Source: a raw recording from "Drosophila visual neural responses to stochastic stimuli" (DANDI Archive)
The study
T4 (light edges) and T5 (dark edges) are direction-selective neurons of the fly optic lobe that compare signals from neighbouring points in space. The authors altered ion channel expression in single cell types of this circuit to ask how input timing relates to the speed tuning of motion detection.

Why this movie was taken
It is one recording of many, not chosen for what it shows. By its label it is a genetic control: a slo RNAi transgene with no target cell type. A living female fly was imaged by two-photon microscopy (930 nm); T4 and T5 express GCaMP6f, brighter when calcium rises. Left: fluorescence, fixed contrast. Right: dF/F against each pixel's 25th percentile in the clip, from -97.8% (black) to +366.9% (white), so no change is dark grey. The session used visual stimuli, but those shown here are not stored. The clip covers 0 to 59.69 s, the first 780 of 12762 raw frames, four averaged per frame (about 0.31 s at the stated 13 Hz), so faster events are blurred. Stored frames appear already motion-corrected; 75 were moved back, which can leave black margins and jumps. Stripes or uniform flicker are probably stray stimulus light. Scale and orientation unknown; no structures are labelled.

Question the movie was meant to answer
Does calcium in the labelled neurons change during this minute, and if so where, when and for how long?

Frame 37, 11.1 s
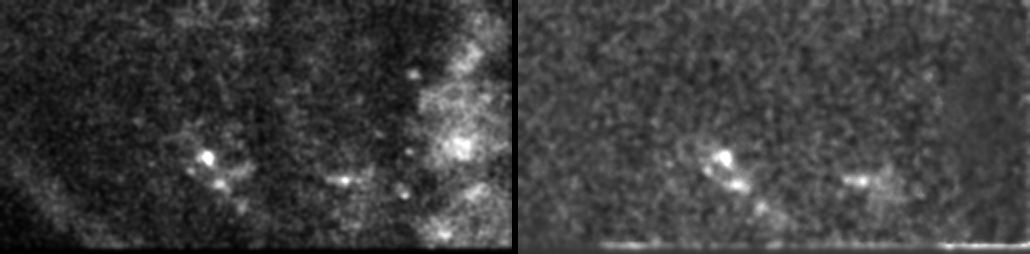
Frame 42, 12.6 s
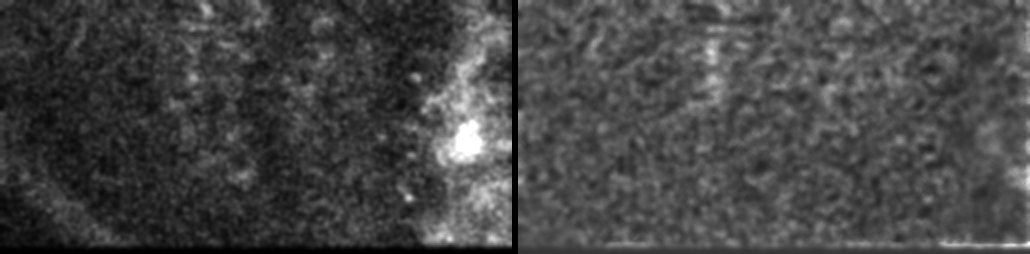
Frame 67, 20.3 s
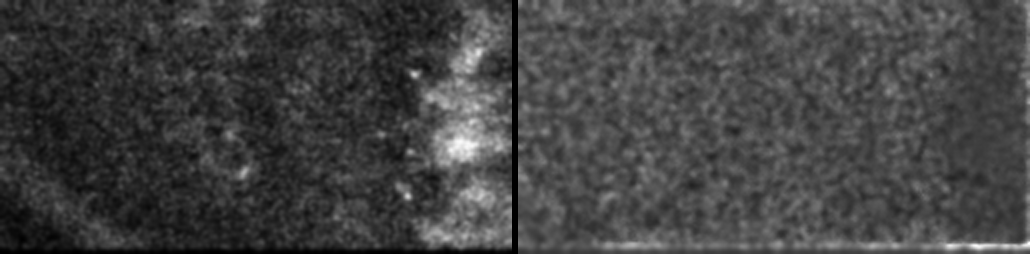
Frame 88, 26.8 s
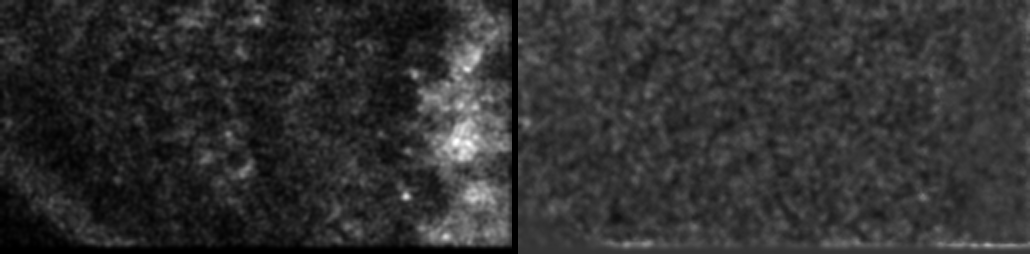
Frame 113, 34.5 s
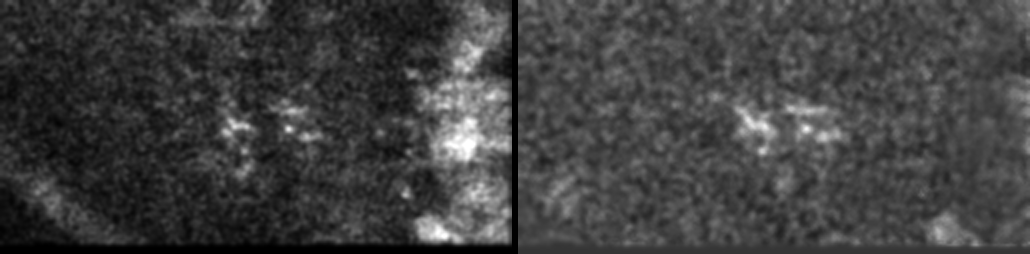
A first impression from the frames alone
Strips are ordered A-B-B-A by preferred direction, as the four lobula plate layers would be if edges move obliquely. Seen: bouts one, two and five use the outer strips, the farthest from and the nearest to the dense band. Reversed bouts three and four use the two strips between them (34.5 and 47.1 s against 11.1, 23.7 and 59.7 s). The order is therefore A, B, B, A, and in each bout both sites advance together. The summary left the second site unexplained. Established: lobula plate layers 1 to 4 prefer front-to-back, back-to-front, up and down. Inference: an oblique edge with one horizontal and one vertical component, for example front-to-back plus down, would drive layers 1 and 4. Its reversal would drive layers 2 and 3, giving A-B-B-A without a second map. Use of the same strips in brightening and darkening bouts fits terminals, where T4 and T5 share layers, better than dendrites. It does not tell which end is layer 1.

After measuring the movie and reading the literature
Four fly-brain strips respond by motion direction
In one fly, calcium waves moving one way used the two outer of four neighbouring strips and waves moving the other way used the two inner ones, which fits the known motion-direction layers of the lobula plate, although all four strips were visible side by side over only about a quarter of the field.

What could not be tested comes first. The stimulus file, separate cardinal directions and histology are all missing, so neither an oblique edge nor the identity of the layers can be shown from this clip.

T4 and T5 cells send their axons to the lobula plate, whose four layers prefer front-to-back, back-to-front, up and down (established). The first reader proposed that four dim strips in one control fly are these layers, driven in pairs.

The direction-specific pattern is real. In 5 of 5 bouts calcium crosses the field, three times upwards in the image and twice downwards. Same-direction maps correlate at 0.34-0.72 and opposite ones at -0.05 to 0.08. Strips defined from bouts 1 and 3 kept their preference in the three held-out bouts, 4 of 4 strips. Brightening and darkening bouts share strips, as terminals would.

The geometry is weaker than stated. The order outer-inner-inner-outer is present in 6 of 26 image rows; mixing the directions gives none. Higher up, the outer right strip is missing; lower down, the inner right one is. The two sites move together in 4 of 5 bouts, not in bout 4, which overlaps motion jumps, and the right site lags in bouts 1, 2 and 5.

In 5 of 5 other movies two neighbouring strips prefer opposite directions. None shows four strips convincingly, and one shows nested U-shaped bands. A folded two-layer explanation therefore remains possible.

Four lobula plate layers is still the best reading, about 65%. Whether the screen edge was oblique is open: a cardinal edge seen by a tilted head or by eye regions with non-cardinal tuning could do the same, though one study found layers C and D uniformly tuned, which does not predict the patchy right pair. Fibres on the left and soma-like lumps on the right suggest that layer 1 is on the left (inference).

The principle is in print. Yue and colleagues (opened) found that diagonal motion activates regions of its two cardinal components and hardly the other two; combined with the known layer order, A-B-B-A follows. What is left is a travelling edge seen sweeping two strips in one fly. The source paper could not be opened. Averaging, smoothing and motion correction could blur timing but not create direction-specific places; the single imaging plane could make strips look partial or folded. This is a sound but partial observation with an ordinary likely explanation.

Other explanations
These first two share the lobula plate layers; percentages 2-5 are for rivals to layer identity.
1. Same four layers but a cardinal screen edge, made oblique by head tilt or non-cardinal local tuning (about 35%). For: tuning of layers A and B changes with dorsoventral place, and heads were tilted about 30 degrees in that study; the right pair is local; one adjacent pair dominates in other flies. Against: layers C and D kept uniform up or down tuning there, so local tuning alone explains the right pair's patchiness poorly. Neither stimulus nor head angle is stored.
2. Two layers of a folded neuropil cut twice by the plane (nested U), about 15%. For: inner strips converge downwards; nested U in 15982718; order A-B-A low down. Against: outer strips do not converge likewise; no room for two silent layers between the inner strips.
3. Right side is one layer whose preference flips with height, about 12%. For: outer-right and inner-right share few rows; at y=180-190 inner-right is only 0.5-2.4, at y=110-130 outer-right is 2 or less. Against: at y=150-160 both respond, 10.0/8.7 and 7.8/9.9, in separate places.
4. Two neuropils, or dendrites, about 7%. For: lag of the right site; unequal spacing. Against: light and dark edges share strips.
5. Motion artefact, stray light or noise, about 1%. Against: held-out, mixed-label and bout-free controls.

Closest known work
PMC5047565 (Yue 2016; opened), nearest: GCaMP5 in T4/T5 terminals of the lobula plate; 45-degree backward-downward gratings activate regions overlapping backward (34.8%) and downward (48.1%) but hardly upward or frontward (5.6%, 3.0%). Same: two components driven together, the opposite ones unused. Differs: known stimulus, gratings averaged over time, n=15; here a travelling edge, stimulus unknown. Left as new: only that two separated strips are seen swept in one bout, in one fly.
PMC8769539 (Henning 2022; passages read): ON and OFF edges; layers A and B tuned to diagonals that vary with dorsoventral place, C and D uniformly up and down. Differs: no A-B-B-A map for one edge axis in the passages read.
PMC12488493 (Nature 2025; passages read): T4 preferred directions depart from cardinal away from the eye's centre. Differs: H2 recording and EM, no layer imaging in the passages read.
PMC5582866 (abstract only): four cardinal subtypes.
Maisak 2013 (seen only as a reference): the four-layer directional map.

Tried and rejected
Tests that the claim needs and could not be run: edge direction from a stimulus file, four cardinal directions shown separately, histology, all 12762 raw frames.
Noise: rejected by bout-free windows, held-out strips and mixed labels. Motion jumps: bout 3 lies outside them and gives the bout 4 map (r 0.51).
Came out against: A-B-B-A in only 6 of 26 rows; joint advance fails in bout 4 (r 0.04); right site lags in bouts 1, 2, 5; no convincing repeat in 5 other movies.
Map correlations in other movies: same-direction exceeds cross-direction for bouts 1-4 in four of five; 15982970 has an exception (0.54 against 0.34). Bout 5, cut by the clip end, is unreliable outside the main movie.
Processing: four-frame averaging and smoothing blur timing and widths but cannot make direction-specific places; my measures use the fluorescence panel, not dF/F. A single oblique optical plane could produce partial or folded strips.

